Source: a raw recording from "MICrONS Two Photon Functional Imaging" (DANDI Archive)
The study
Excitatory neurons in about a cubic millimetre of one male mouse's visual cortex (P75-81), where primary visual cortex meets three higher visual areas, were imaged over several days with a two-photon mesoscope. The same tissue was later reconstructed by electron microscopy, to ask how visual responses relate to synaptic wiring.

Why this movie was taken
It is one of many raw recordings in that survey, not chosen for its content. The mouse is awake and head-fixed on a treadmill, with the screen in its left visual field. The single panel shows GCaMP6 fluorescence in excitatory neurons (brighter as calcium rises with firing) in one plane 340 µm deep, 1100 x 620 µm, 2.5 µm per pixel. Area borders are not marked, and the picture may be rotated or mirrored. Screen: oriented noise drifting in a series of directions, in blocks to 3.7 s, 3.8-18.8, 18.9-33.8 and 33.9-48.9 s; a rendered first-person 3D scene, 49.0-58.9 s; a sports video from 59.0 s. Mean treadmill speed is at most 0.2 cm/s. Pupil radius (camera pixels) is 53 at 15-18 s, 20 at 33-39 s and 52-55 from 45 s. There are 188 frames, about 0.32 s apart, each averaging two raw frames, with slight smoothing, fixed contrast and no motion or bleaching correction; single spikes cannot be resolved.

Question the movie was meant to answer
Which cells or regions change in brightness, when, and does any change accompany the screen stimulus or pupil size?

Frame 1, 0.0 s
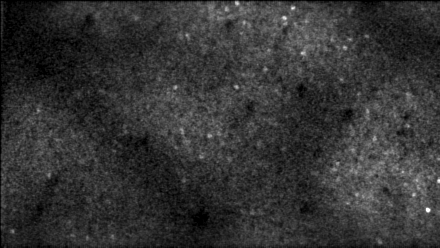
Excitatory neurons of mouse visual cortex, probably in lower layer 2/3 or layer 4 at 340 µm, take in visual drive from thalamus and neighbouring cells. When they spike, voltage-gated channels admit calcium, which binds GCaMP6 and raises its fluorescence; the signal then outlasts the spikes as calcium is cleared and the indicator unbinds. Many such cells are known to prefer particular orientations or directions, and arousal, which pupil size tracks, can change their gain. The recording will test whether cells or whole areas follow the changing noise directions, the 3D scene and the sports video, or instead follow the pupil.

At this moment, with drifting noise on screen, only a sparse minority of cell bodies stand out, including one very bright cell near the tissue edge in the close-up. Most somata merge into a diffuse glow, the neuropil of fine dendrites and axons, which pools many processes. Broad dark bands are probably shadows of surface vessels, and compact dark spots are probably penetrating vessels, so the patchy neuropil need not mean patchy activity. A single frame cannot separate firing from high resting fluorescence: the brightest cell could be active, or overfilled with indicator and constantly bright. Changes over time will decide.

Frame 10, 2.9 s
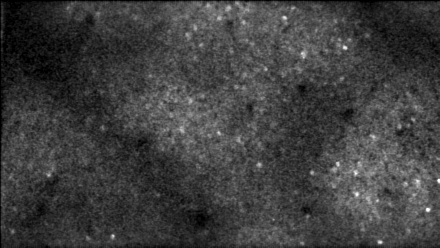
Different excitatory neurons are taking over the activity while the noise keeps drifting. In the central patch, two somata that were bright at the start fade over one to two seconds, consistent with firing that stopped and calcium being cleared. Another soma nearby emerges by about 1.0 s and stays bright, so it probably keeps firing or has not yet cleared its calcium. Several cells in the patch beside the tissue edge flash at 0.3-0.6 s and mostly dim within a second, and one in the upper patch comes on by 1.3 s and stays. Cells tuned to different directions could produce this turnover as the noise direction changes, but the direction times are not given, and spontaneous firing remains possible.

Beneath this exchange, the neuropil brightens in every patch, by about 10-25% in most and about 40% in the centre. The field therefore shares a slow rise in pooled activity, probably from common input, while single somata go up or down on their own. The brightest cell near the edge barely changes, which favours high resting fluorescence, although sustained firing or display saturation could also hide changes.

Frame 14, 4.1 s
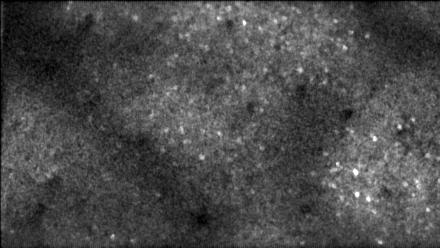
Excitatory neurons are recruited one after another, and several start before the new noise block at 3.8 s, so the block change cannot have triggered them. In the patch beside the tissue edge, one soma jumps in brightness at 3.2 s, two others climb steadily to 3.5 s and a further one comes on mainly at 4.1 s. An upper-patch cell also turns on at 3.2 s. Abrupt rises that persist fit bursts of spikes followed by slow calcium clearance and indicator unbinding, perhaps driven by direction changes within the block.

The very bright cell near the edge fades from about 3.5 s and loses nearly half its brightness by 4.1 s, so constant resting fluorescence is unlikely; it was probably firing.

The neuropil now swells across the whole field, by about 10-20% in most patches and about 40% in the patch opposite the edge cluster, where one soma fades at the same time. The swell is already under way before 3.8 s. It suggests shared input reaching many processes in all patches, with each patch weighting it differently.

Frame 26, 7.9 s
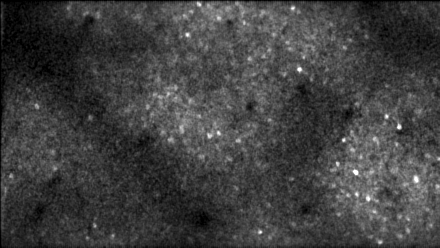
Excitatory neurons keep handing activity from one to another well inside the new noise block, so the block's onset alone does not explain their timing. In the patch opposite the edge cluster, a soma beside the vessel brightens by 5.4 s, peaks near 6.0 s and dims over the next two seconds. Another, in the neighbouring shadow, follows a similar course, and a third appears abruptly at about 7.0-7.3 s. Fast rises and slower decays fit brief spike bursts followed by calcium clearance.

Elsewhere, one edge-cluster cell turns on at 5.4 s and an upper-patch cell by 6.7 s; both stay bright, probably through continued firing or lingering calcium. Several more edge cells, including one beside the small vessel, come on together at 7.0-7.6 s, which suggests common input.

The field-wide neuropil swell ebbs while these somata come on, most in the opposite patch (about 25% since 4.1 s) and least in the edge patch (about 7%). Pooled input and local output need not change together. Pupil size is steady at 29, so arousal as read from the pupil does not explain the ebb. Direction tuning could drive the turnover, but spontaneous firing fits too.

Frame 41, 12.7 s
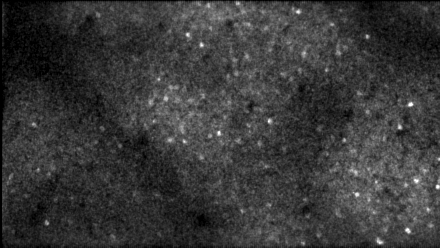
The whole field, not one patch, swells briefly and then quiets within one noise block. Neuropil rises about 10-20% in every patch between 8.9 and 9.8 s. By 12.7 s it has dropped by about a quarter in the edge, upper and opposite patches, though little in the centre. No block change falls here. The pupil is dilating, from a mean of 29 at 6-9 s to 38 at 9-12 s, so the quieting accompanies rising arousal; a shared input that ends, or a favoured noise direction passing, could also produce it.

Edge-patch somata follow their own schedules. Two near its upper and inner borders fade gradually from about 9 s. A strong one holds until about 12.1 s and has lost nearly half its brightness by 12.7 s, probably as firing stops and calcium clears. Another strengthens to a peak near 10-11 s and dims. As the neuropil falls, a different soma turns on at 12.1 s and strengthens. The cell beside the vessel dims until 11.1 s, then rebrightens by 12.1 s, suggesting renewed firing.

Elsewhere, a central soma and an upper-patch soma also appear by 12.1 s, so cells are recruited in several patches while the pooled signal declines.

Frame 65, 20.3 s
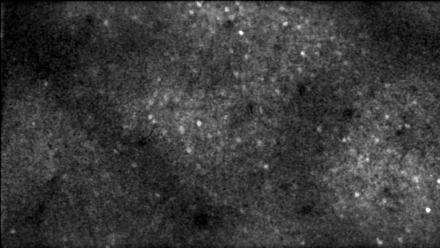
As the pupil dilates (mean 48 at 12-15 s, 53 at 15-18 s), the neuropil sinks to a low plateau across the whole field, while single excitatory neurons keep trading activity. High arousal here goes with less pooled activity rather than more, as if shared input weakens while selective cells still fire. At about 14.0 s, two somata in the upper part of the edge patch and another farther in light up together, then fade over the next 1-3 s. Their shared timing suggests common input, perhaps a noise direction that suits all three. Several central somata flash on a similar schedule.

Other edge-patch cells outlast them. One beside a steadily visible soma joins it by 16.5 s and remains visible, and one near the patch's outer corner strengthens to 20.3 s, which fits sustained or repeated firing.

The noise block changes near 18.8 s without an abrupt shift. By 20.3 s a different upper soma is bright, a central soma has strengthened, and neuropil is recovering slightly in every patch as the pupil narrows to 36. A delayed response to the block is possible, but the recovery is gradual and matches the pupil as well. The vessel-side cell fades, probably as its calcium clears.

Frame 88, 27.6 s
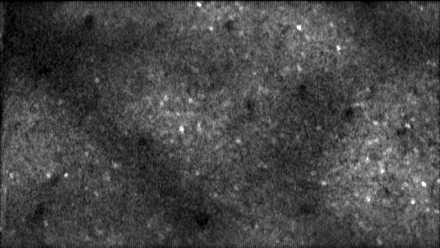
Excitatory neurons in the patch opposite the edge cluster, quiet at 20.3 s, now fire in relay midway through the third noise block. Two widely separated somata light up by 21.6 s. The upper one fades within about 2-3 s, while a neighbour above it peaks near 23.2-23.8 s and then dims; the lower one declines more slowly, probably because it fired more or clears calcium more slowly. One soma beside the vessel's upper end strengthens slowly from about 24.5 s, another joins abruptly by 26.4 s, and the first is strongest near 27 s, suggesting renewed firing. Direction changes could drive this order, but spontaneous firing fits too.

The neuropil moves together in all patches: up by about 21.6 s, down by 24-25 s, then up again by 26-27.6 s. The opposite patch gains most, about 40% over the interval against about 14% in each of the others. The pupil is meanwhile narrowing (30, 29, then 26), so the net rise accompanies falling arousal, though the dip in between does not. Even so, the outer-corner edge cell and a long-lasting central soma fade while two upper-patch somata brighten, so cell-specific firing persists.

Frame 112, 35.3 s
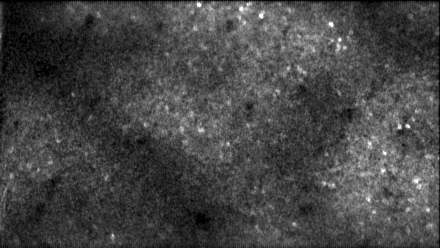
Excitatory neurons work against a high, fairly steady neuropil plateau across the field as the pupil narrows further (26 to 23, then 20). The pooled signal stays strong in every patch from about 28 to 35 s, with no distinct edge-patch swell and collapse, though activity leans gradually away from the opposite and central patches toward the edge and upper ones. This fits a quieter, low-arousal cortex with strong shared input.

Over it, edge-patch core somata relay. Some come on by 28-29 s, and two peak near 31.4 s and fade over the next 1-3 s, consistent with a burst followed by calcium clearance. A cell beside the patch's small vessel switches on at 30.5 s; its neighbour dips to 31.4 s, then rebrightens by 32.7 s, and both are still visible at 35.3 s.

The central soma, brightest at about 28-30 s, declines by 31.4 s. One of a lower upper-patch pair is bright from 28.3 s, its partner joins by about 29 s and strengthens after 30.5 s, and both dim by 34.0 s.

With the pupil smallest, one upper-patch soma appears at 34.0 s and several more by 35.3 s. Low arousal therefore does not silence this network. The later onsets could answer the new block at 33.9 s, but the 34.0 s one seems too early for GCaMP6 to report it confidently.

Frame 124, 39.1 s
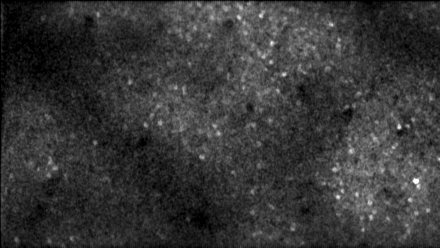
While the pupil stays small (mean 20 from 33 to 39 s), excitatory neurons in the edge patch fire in relay over strong neuropil, so low arousal does not prevent strong, selective activity. Several somata along its inner upper border light up together at 35.9 s and mostly fade over the next 2-3 s, consistent with a shared burst followed by calcium clearance. Others farther down the border emerge by 37.2 s, and more in the lower patch by 37.8 s. The outer-corner cell peaks near 36 s and then dims, while one of a long-lit pair flares at 39.1 s. Beside the small vessel, one neighbour fades as the other persists, which suggests separate firing.

The upper patch also hands over: its earlier bright group weakens as a chain of somata near its lower border strengthens at 38.4-39.1 s. This may follow changing noise directions, though their times are unknown.

From 37.5 s the neuropil falls steeply in every patch, losing about 30% by 39.1 s in the middle of the noise block. Shared input has probably dropped, as happens when cortex shifts toward a more aroused state, but the three-second pupil averages cannot show whether dilation has begun.

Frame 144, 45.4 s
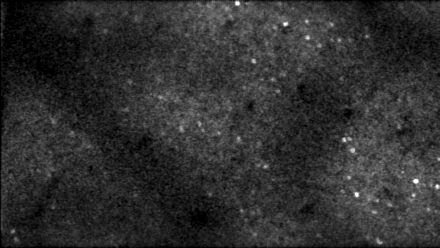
Excitatory neurons shift toward a sparser pattern, a few strong somata against dim neuropil, as the pupil dilates from a mean of 20 to 33, 44 and then 53. The neuropil is dim in every patch, low at 41 s, rebounding partly near 43 s and sinking again by 45.4 s, with no block change to explain it. In other work, dilation during quiet wakefulness accompanies weaker slow membrane fluctuations in V1 [PMC6331430], and arousal hyperpolarizes the higher visual area LM [PMC5883328]. A similar withdrawal of shared, slow input would dim pooled processes while leaving selected cells firing. Larger blood volume during arousal could absorb some light, but should not favour particular cells.

In the edge patch, the long-lit pair separates: one cell stays bright to 45.4 s, while its partner fades after 43.2 s. A lower soma strengthens from 41.3 to 43.2 s and stays bright, and a trio along the inner border switches on by 44.5 s. The soma beside the small vessel fades by then.

In the upper patch, adjacent somata peak near 41.3 s and dim by 43.2 s, when an outer cell peaks; several others are bright only by 45.4 s. The staggered onsets favour firing.

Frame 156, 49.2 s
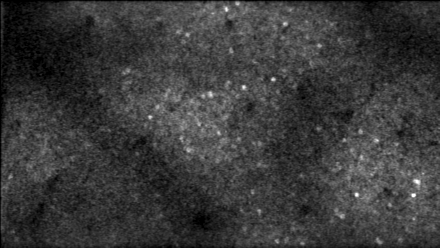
Excitatory neurons in the central patch build up activity during the last two seconds of noise, before the 3D scene starts at 49.0 s, so the scene cannot have started it. Central neuropil brightens from about 47.3-48.0 s, by roughly 40% over the interval, against about 10% in the edge and upper patches. Somata join in sequence. One beside the central vessel emerges by 46.1 s and is strong from 47.3 s, another along the patch's upper border appears at 48.0 s, and one at its outer border is clear by 48.9 s. This fits growing focal input, perhaps from a favoured noise direction.

Meanwhile the edge patch's inner-border trio fades by about 47-48 s, while the lower soma persists and a neighbour of the surviving long-lit cell strengthens by 47.3 s. Several upper-patch cells also hand over.

The pupil stays dilated throughout (52-53), and neuropil outside the centre is near its lowest of the recording until 48 s, so a local drive can raise one patch even in this aroused state. At 49.2 s opposite-patch neuropil steps up by about a fifth. That is only just late enough to be a first response to the scene, and one frame cannot settle it.

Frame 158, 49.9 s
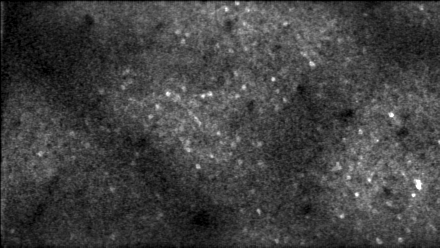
Excitatory neurons across the field begin a common surge within about a second of the 3D scene starting. Neuropil climbs 10-25% in every patch between 49.2 and 49.9 s, the first field-wide rise in this recording to begin at a stimulus change. At 49.9 s, a strong soma appears in the upper edge patch, one at the upper patch's lower border, others along the central patch's borders, and a weaker one in the opposite patch. This delay is long enough for visually driven spikes to raise GCaMP6 fluorescence, so a response to the scene's new content is plausible. The pupil was already wide and stays so (52-53), which makes an arousal change an unlikely trigger. Several previously bright upper and central cells dim, suggesting a changed ensemble rather than uniform gain.

A thin process in the central patch also stands out, faint at 49.5 s and clear at 49.9 s, probably a dendrite carrying calcium. Beside the surviving long-lit edge cell, a neighbour switches on at 49.5 s. The vessels hold their position and contrast, so the surge is not mainly tissue moving through the plane.

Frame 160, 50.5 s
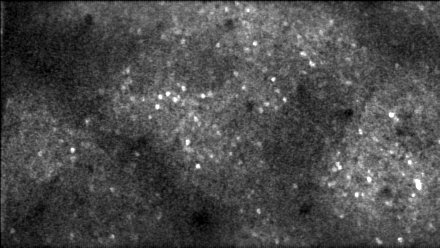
Excitatory neurons across all the patches join a growing ensemble 1.2-1.5 s after the 3D scene began, which strengthens the case for a visual response. Along the central patch's upper border, several somata emerge around an already bright cell by 50.2 s and form a strong cluster by 50.5 s, while a lower central soma also brightens. An opposite-patch soma switches on by 50.2 s, as does an upper-patch cell beside one recruited earlier. In the edge patch, an inner-border group and scattered core cells strengthen.

Neuropil climbs steeply everywhere, another 10-25% in 0.6 s. By 50.5 s each patch is well above its last noise level, by roughly 35% in the centre and 50-60% elsewhere. Rising this fast in axons and dendrites across about a millimetre of cortex suggests strong shared drive, from the eyes through thalamus, with recurrent excitation perhaps adding to the spread. Dim regions gain in proportion to their own brightness, so added light from the screen does not explain it.

Somata from 49.9 s persist, and staggered onsets fit neurons preferring different scene features. Some cells dim, so recruitment is not uniform. The pupil was already dilated, so a new dilation is an unlikely trigger.

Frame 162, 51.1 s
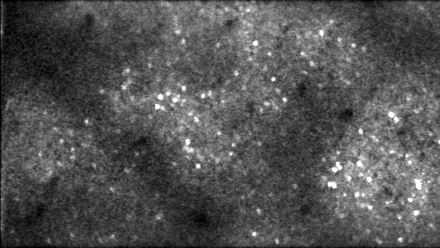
Excitatory activity reaches a peak across the field about two seconds into the 3D scene. By 51.1 s neuropil stands about 60-90% above its level just before the scene in every patch, and bright somata are several times as numerous as at the end of the noise. In the edge patch, a third inner-border soma joins an already lit pair, and just below, one soma switches on by 50.8 s and a close neighbour flares by 51.1 s. A core soma, another near the lower outer side and the partner of the strong upper soma also strengthen over successive frames. These stepwise rises fit repeated spiking that adds calcium faster than it is cleared, probably through shared visual drive and perhaps local recurrent excitation.

Recruitment is not confined there: an upper-patch soma and a neighbour of the bright lower central cell also come on, while the central cluster persists. This supports a sustained response to the scene, though its content is unknown.

By contrast, the bright opposite-patch soma falls to about half its peak between 50.5 and 51.1 s but remains visible, consistent with a brief burst followed by calcium clearance.

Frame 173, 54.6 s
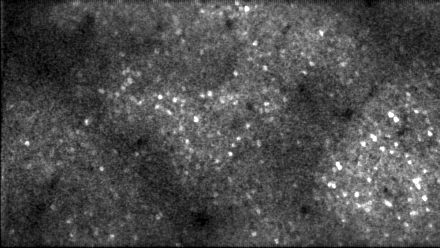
Excitatory neurons keep the edge patch active 3-6 s into the 3D scene, but the membership of the active group turns over, so the scene response looks more like a relay on a sustained background than one onset burst. In the patch's upper core, one soma switches on by 51.8 s, a neighbour by 52.4 s and two more together by 53.0-53.4 s. The first has dimmed slightly by 54.6 s while the pair persists. An outer cell also comes on by 51.8 s and a lower one at 53.4 s. Meanwhile one of the inner-border trio and a core soma fade over 2-3 s, consistent with calcium clearance after firing drops. The bright upper pair holds throughout, probably by continued firing.

Bright somata are most numerous near 53.4 s, about five times the count at the end of the noise. Neuropil stays near its peak in the edge and central patches and slips by about 7% in the upper and 15% in the opposite patch.

The central cluster thins and its lower somata fade early, while a soma below the cluster and another along the upper border strengthen by 52.4 s. Changing scene features could drive this order, though comparable relays occurred during noise. New upper- and opposite-patch cells come on by about 54.3 s.

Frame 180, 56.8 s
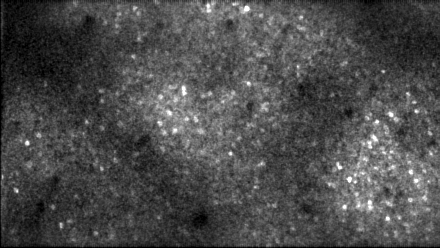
Excitatory neurons in the central patch shift activity toward its outer side, 6-8 s into the 3D scene, while the scene still plays. Between 55.3 and 55.9 s a compact group of somata gathers around several already lit cells, and over the interval central neuropil rises by about 9% while it slips by 3-9% in the other patches. A new soma above the group is bright by 56.2 s, its close neighbour by 56.5 s and another below by 56.8 s. Neuropil and somata rising together in one patch suggest focal shared input, perhaps from a scene feature reaching this part of the visual map, with local recurrent excitation possibly adding.

Meanwhile the lower central chain fades, except its lowest member, and several upper-patch cells dim. In the edge patch, one of the long-held upper pair and an inner-border pair weaken, but neuropil stays strong and another soma flares by 56.5 s.

The cluster's persistence and staggered recruitment favour real firing. With the pupil steady and wide (55), and patches moving in opposite directions, a general arousal change is an unlikely cause.

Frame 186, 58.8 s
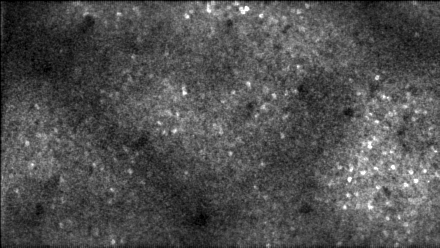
Excitatory activity moves between patches while the 3D scene is still playing, so the sports video at 59.0 s cannot be the cause. The central cluster that gathered near 55.9 s dims from about 57.5 s, and central neuropil falls by about 9% over the interval. That fits a brief focal drive ending and calcium then being cleared, perhaps because a scene feature moved on. A close pair above the cluster stays bright, so the loss is not uniform.

The opposite patch does the reverse: its neuropil jumps by over 40% between 57.8 and 58.8 s, the largest change in the field, although its brightest soma weakens. Incoming axons or many dim dendrites probably carry this surge, perhaps as a moving scene feature enters that part of the visual map.

Edge-patch neuropil dips at 57.8 s and regains its strength by 58.8 s as its active cells turn over: core somata strengthen from about 57.5 s, another at the upper border appears by 57.8 s and persists, and several inner-border cells fade. Upper-patch somata near the tissue border also stand out by 58.8 s.

These diverging patches argue against a common arousal change, and the pupil stays dilated.

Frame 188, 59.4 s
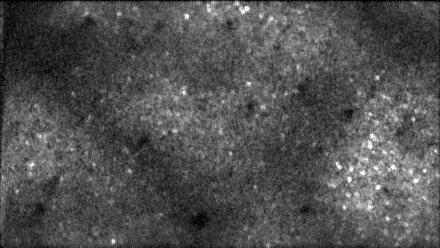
Excitatory neurons in the edge and opposite patches continue a turnover that began before the switch to the sports video at 59.0 s, so only part of it could be a response. Opposite-patch neuropil, already surging before the switch, climbs only another 8% or so. A lower-core edge soma, faint before the switch, is stronger by 59.1 s, probably too soon for video-driven spikes to show clearly in GCaMP6. By 59.4 s, an inner-border edge group flares, a soma just above the bright core pair rebrightens, and two opposite-patch somata brighten. Those could be early responses to the video, as somata were also recruited within about a second of the 3D scene's start.

The central patch loses a third or so of the brightness of several border somata by 59.1 s, plausible for cells that have stopped firing, while its neuropil barely changes. Neuropil elsewhere is also nearly level, so the video has produced no field-wide surge by 59.4 s. Many strong edge somata stay lit across the switch, so the video has not reset the ensemble. Persistence of the new cells is still untested.

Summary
Excitatory neurons in visual cortex receive thalamic and local input. Their spikes admit calcium, which GCaMP6 reports as fast brightening and slower dimming. Here two kinds of activity run together. Small, changing sets of somata relay activity within seconds, mostly without regard to noise-block changes. Beneath them the neuropil, which pools many fine processes, rises and falls across all patches at once. During noise (0-48.9 s) it swells by 4-5 s, sinks to a low plateau by 14-18 s as the pupil dilates, recovers to a high plateau at 28-37 s as the pupil narrows, and drops 40% or more between 37.5 and 41 s as the pupil begins to widen again.

After the 3D scene starts at 49.0 s, neuropil in every patch rises about 60-90% by 51.1 s, and bright somata become about five times as numerous by 53.4 s. Membership then turns over and the patches diverge: a central cluster gathers near 55.9 s and dissolves from about 57.5 s, opposite-patch neuropil jumps at 58 s, and the edge patch stays active. Feature tuning and recurrent excitation probably shape these relays.

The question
The movie answers much of it. Individual somata in all patches change over seconds, and the neuropil changes field-wide. The clearest stimulus association is the surge at 49.2-51.1 s, after the 3D scene begins, with the pupil already wide and steady. It is a single trial, and central activity was rising from about 47 s. In another recording from this mouse, with a steadily wide pupil, the same noise-to-scene switch raised the whole field similarly, but in a third it did not. Noise-block changes at 3.8, 18.8 and 33.9 s bring no distinct reset, and direction tuning is untestable without direction times. The video response is unresolved, since only 59.4 s is late enough.

Pupil size shows a clear but conditional relation. During noise, neuropil in every patch is dimmer when the pupil is larger (correlation about -0.7 to -0.8 across three-second averages), while single somata stay active at either extreme. The scene breaks this relation: neuropil is brightest with the pupil wide. Two slow swings in one minute cannot establish cause, and among the mouse's other recordings some show the inverse relation and others do not.

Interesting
1. Neuropil dims as the pupil widens, yet a few somata stay strong (38-46 s). Arousal may withdraw slow shared input: in other work dilation accompanies weaker slow membrane fluctuations in V1 [PMC6331430], and arousal hyperpolarizes area LM [PMC5883328]. Blood-volume changes could add some dimming. Confidence is moderate. A blank screen, many dilations and a calcium-independent reference fluorophore would test it.

2. Patches that rise together at scene onset later diverge: the centre gains while the others slip at 55-57 s, and the opposite patch jumps at 58 s as the central cluster fades. They could be different areas, or different parts of one visual map. I am confident of the divergence, but not of its cause. Retinotopic mapping and repeated clips would test this.

3. Neuropil is far more uniform across the field than the somata, which switch one by one; other work in V1 likewise finds neuropil more coherent over distance than cells [PMC5519560]. Neighbours do sometimes light together, as in the central cluster at 50.5-51.1 s, and may share input or excite one another. Trial-to-trial correlations after neuropil subtraction, then matching these cells to their synapses in the electron microscopy, would test it. Small movement and neuropil contamination limit single-cell claims, though fixed landmarks barely shift.

